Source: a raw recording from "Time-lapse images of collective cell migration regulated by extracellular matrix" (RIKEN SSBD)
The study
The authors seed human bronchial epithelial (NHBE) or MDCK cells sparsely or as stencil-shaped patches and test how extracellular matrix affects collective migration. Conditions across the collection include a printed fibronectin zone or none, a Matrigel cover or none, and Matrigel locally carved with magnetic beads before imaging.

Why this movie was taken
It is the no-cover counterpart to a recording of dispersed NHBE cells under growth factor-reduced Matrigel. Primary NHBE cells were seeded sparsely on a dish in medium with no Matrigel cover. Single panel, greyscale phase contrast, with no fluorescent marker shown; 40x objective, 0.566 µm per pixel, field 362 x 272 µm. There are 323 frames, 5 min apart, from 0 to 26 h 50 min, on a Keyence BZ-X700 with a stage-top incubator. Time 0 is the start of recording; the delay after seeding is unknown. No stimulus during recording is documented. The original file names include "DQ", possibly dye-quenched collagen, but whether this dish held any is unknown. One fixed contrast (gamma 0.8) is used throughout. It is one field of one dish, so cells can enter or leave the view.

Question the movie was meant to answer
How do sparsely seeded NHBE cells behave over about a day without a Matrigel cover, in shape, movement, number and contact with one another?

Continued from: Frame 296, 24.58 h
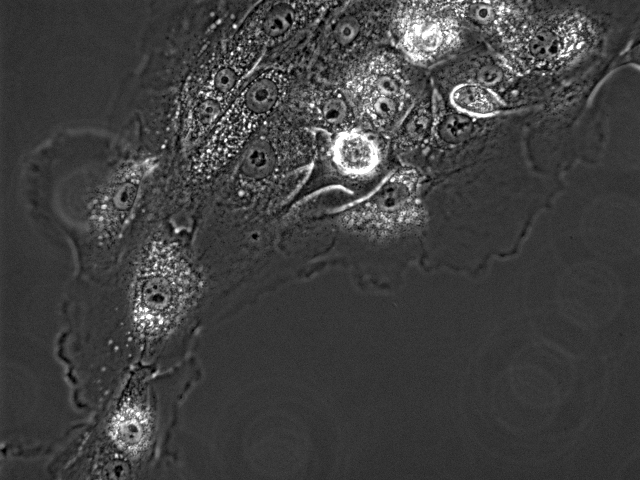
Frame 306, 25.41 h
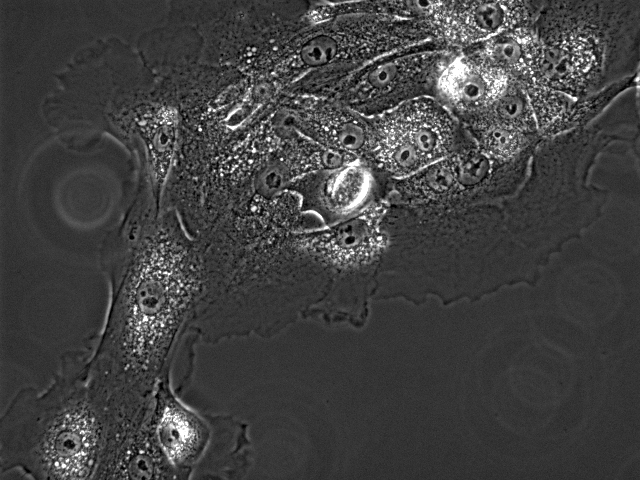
The sheet spreads into the notch as a broad front, and its compacted cells regain adhesive area. Ruffled lamellae advance roughly 20-30 µm onto bare dish, and the binucleate cell, the two newcomers beside it and several upper cells follow by about 25-35 µm. The residents next to the rounded cell move only about 15-20 µm. Traction from the front, pushing from behind, or both could drive this.

A bright-rimmed oval cell among the newcomers loses its rim between 24.83 and 25.25 h and now lies flush with its neighbours. The spherical cell elongates from 25.00 h and its halo breaks into crescents by 25.41 h. Recovery without cleavage suggests crowding or weak adhesion, probably with cortical tension now relaxing.

The outer resident turns, moving about 40 µm along the flank behind a new fan-shaped lamella. Beside it the former leader's outer ruffles collapse by 25.00 h into a taut arc, consistent with myosin contraction. A third cell joins the tail from 24.75 h, reinforcing its role as a bridge. No division is seen.

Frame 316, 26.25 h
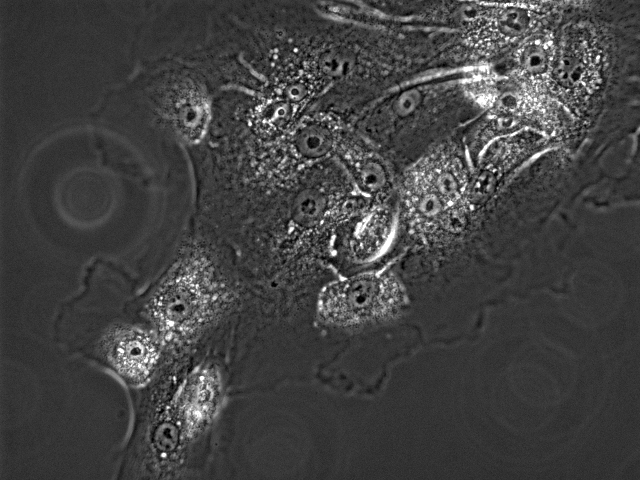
The tail cells are now joining the sheet, which shifts its front toward them. The tail cell on the outer side travels about 65 µm, some 25 µm of it after 26.08 h, behind a ruffled lamella that spreads along the former leader. As it closes on that cell its lower edge becomes a smooth, phase-bright arc, suggesting that adhesion behind gives way and myosin contraction pulls up the rear. The other two tail cells follow by about 20-25 µm, the thicker one losing its outward lamella and lying along the bridge.

The notch front advances 30-40 µm and meets the tail, with the lowest newcomer and the binucleate cell following by 36 and 31 µm. Beyond them the newcomer-side margin draws back, so spreading is not uniform. The large resident lags, and bright borders form around it from 25.83 h, probably as neighbours shear past.

The outer resident compacts as its flank pulls into a taut arc. The rounded cell elongates but remains thick, so its recovery is only partial. No division is seen.

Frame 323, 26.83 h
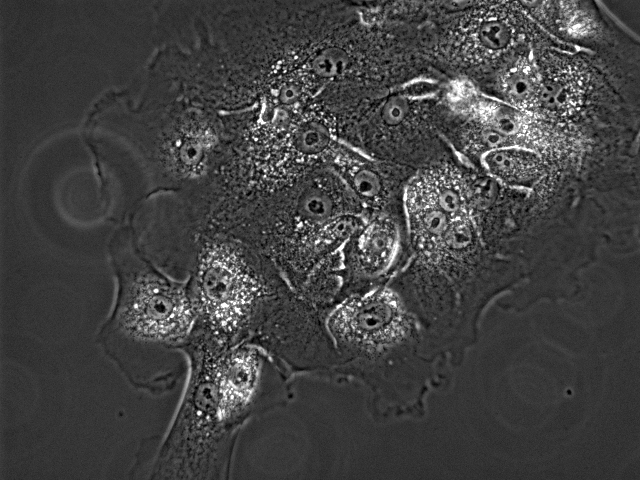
The tail cells pull into the sheet as they join it, and the flank that was a taut arc spreads again. The three tail cells travel about 22-32 µm in 35 min, and the former leader's nucleus moves about 26 µm the same way. A smooth, concave edge stays behind them, consistent with myosin-driven rear retraction. The thick tail cell's lamella meets the sheet front by 26.66 h, and a bright border forms there by 26.75 h.

The outer resident's taut arc fades and a ruffled lamella takes its place, as the cell loses its halo and flattens. That lamella and the outer tail cell's converge by 26.83 h around a small bay, probably residual bare dish. The notch front advances unevenly.

The rounded cell's nucleus becomes clear as its bright rim shrinks, so it is still flattening.

The recording ends with no division seen: this field gained cells by migration and fusion of groups, in a cohesive but continually rearranging sheet.

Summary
Bronchial epithelial cells probably build a sheet by coupling Rac-driven lamellae, integrin traction and myosin contraction through cell-cell contacts; none of these molecules is labelled here. At 0 h about five spread cells ruffle around their free edges. By 1.58 h four form a cluster, and by 3.58 h six form an island whose ruffles persist mainly on outward edges. The island keeps migrating and rotating. A border opens at 5.92 h, reseals at 6.58-6.75 h, reopens and tears widely by 8.25 h, then closes again by 10.00 h. The island fuses with incoming cells near 13.2 h and with a larger group by 20.16 h. From then on, newcomers compact the centre, where seams brighten and nuclei blur or disappear, suggesting overlap; crowding partly relaxes after 23.66 h. Throughout, margins alternate between ruffled lamellae and smooth, taut arcs. A tail proves to be a bridge that brings in three more cells from about 23.9 h. By 26.83 h a continuous but still rearranging sheet fills much of the field.

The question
Without a cover, the NHBE cells change from separate radial or spindle forms into polarised, flattened members of a cohesive sheet. They stay motile after contact, exchange neighbours, and sometimes contract and respread. Visible cells rise from about five (0 h) to roughly two dozen nuclei (26.83 h) through immigration and group fusion; no division is seen. The movie answers clearly for shape, movement and association (0, 12.25, 20.16 and 26.83 h), but only partly for number, because cells cross the field edge, some overlap and some are binucleate. It cannot show what the missing Matrigel causes. In the one covered recording cells stay narrower and form thin chains that break, but one field of each needs replicates.

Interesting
1. Margins switch repeatedly between taut arc and lamella, often within 10-30 min (20.33-20.75 and 22.58-23.25 h). This could reflect reversible Rac-myosin antagonism. The switching is certain, the mechanism a guess. Image Rac and RhoA sensors with labelled myosin, use traction microscopy, and inhibit ROCK.

2. Newcomers appear to override residents: nuclei vanish and reappear (15.16-15.83 h), and cytoplasm crosses a persistent seam (22.50 h). Immature junctions may permit overlap under compression. Moderately sure; test with mosaic membrane labels, confocal sections and E-cadherin staining.

3. No division is seen in nearly 27 h. One founding cell already has two nuclei at 2.25 h, and another cell rounds for over two hours, then partly flattens without cleaving. The covered recording does show one cell round up and cleave within about an hour (near 25-26 h), so division would be visible at this sampling and NHBE cells in this dataset can divide. Slow cycling, senescence of some cells or earlier failed cytokinesis remain possible. The absence of observed division is fairly secure, its cause unknown. Test with EdU, Ki-67, senescence markers, and live histone and membrane labels; check other fields for phototoxicity.

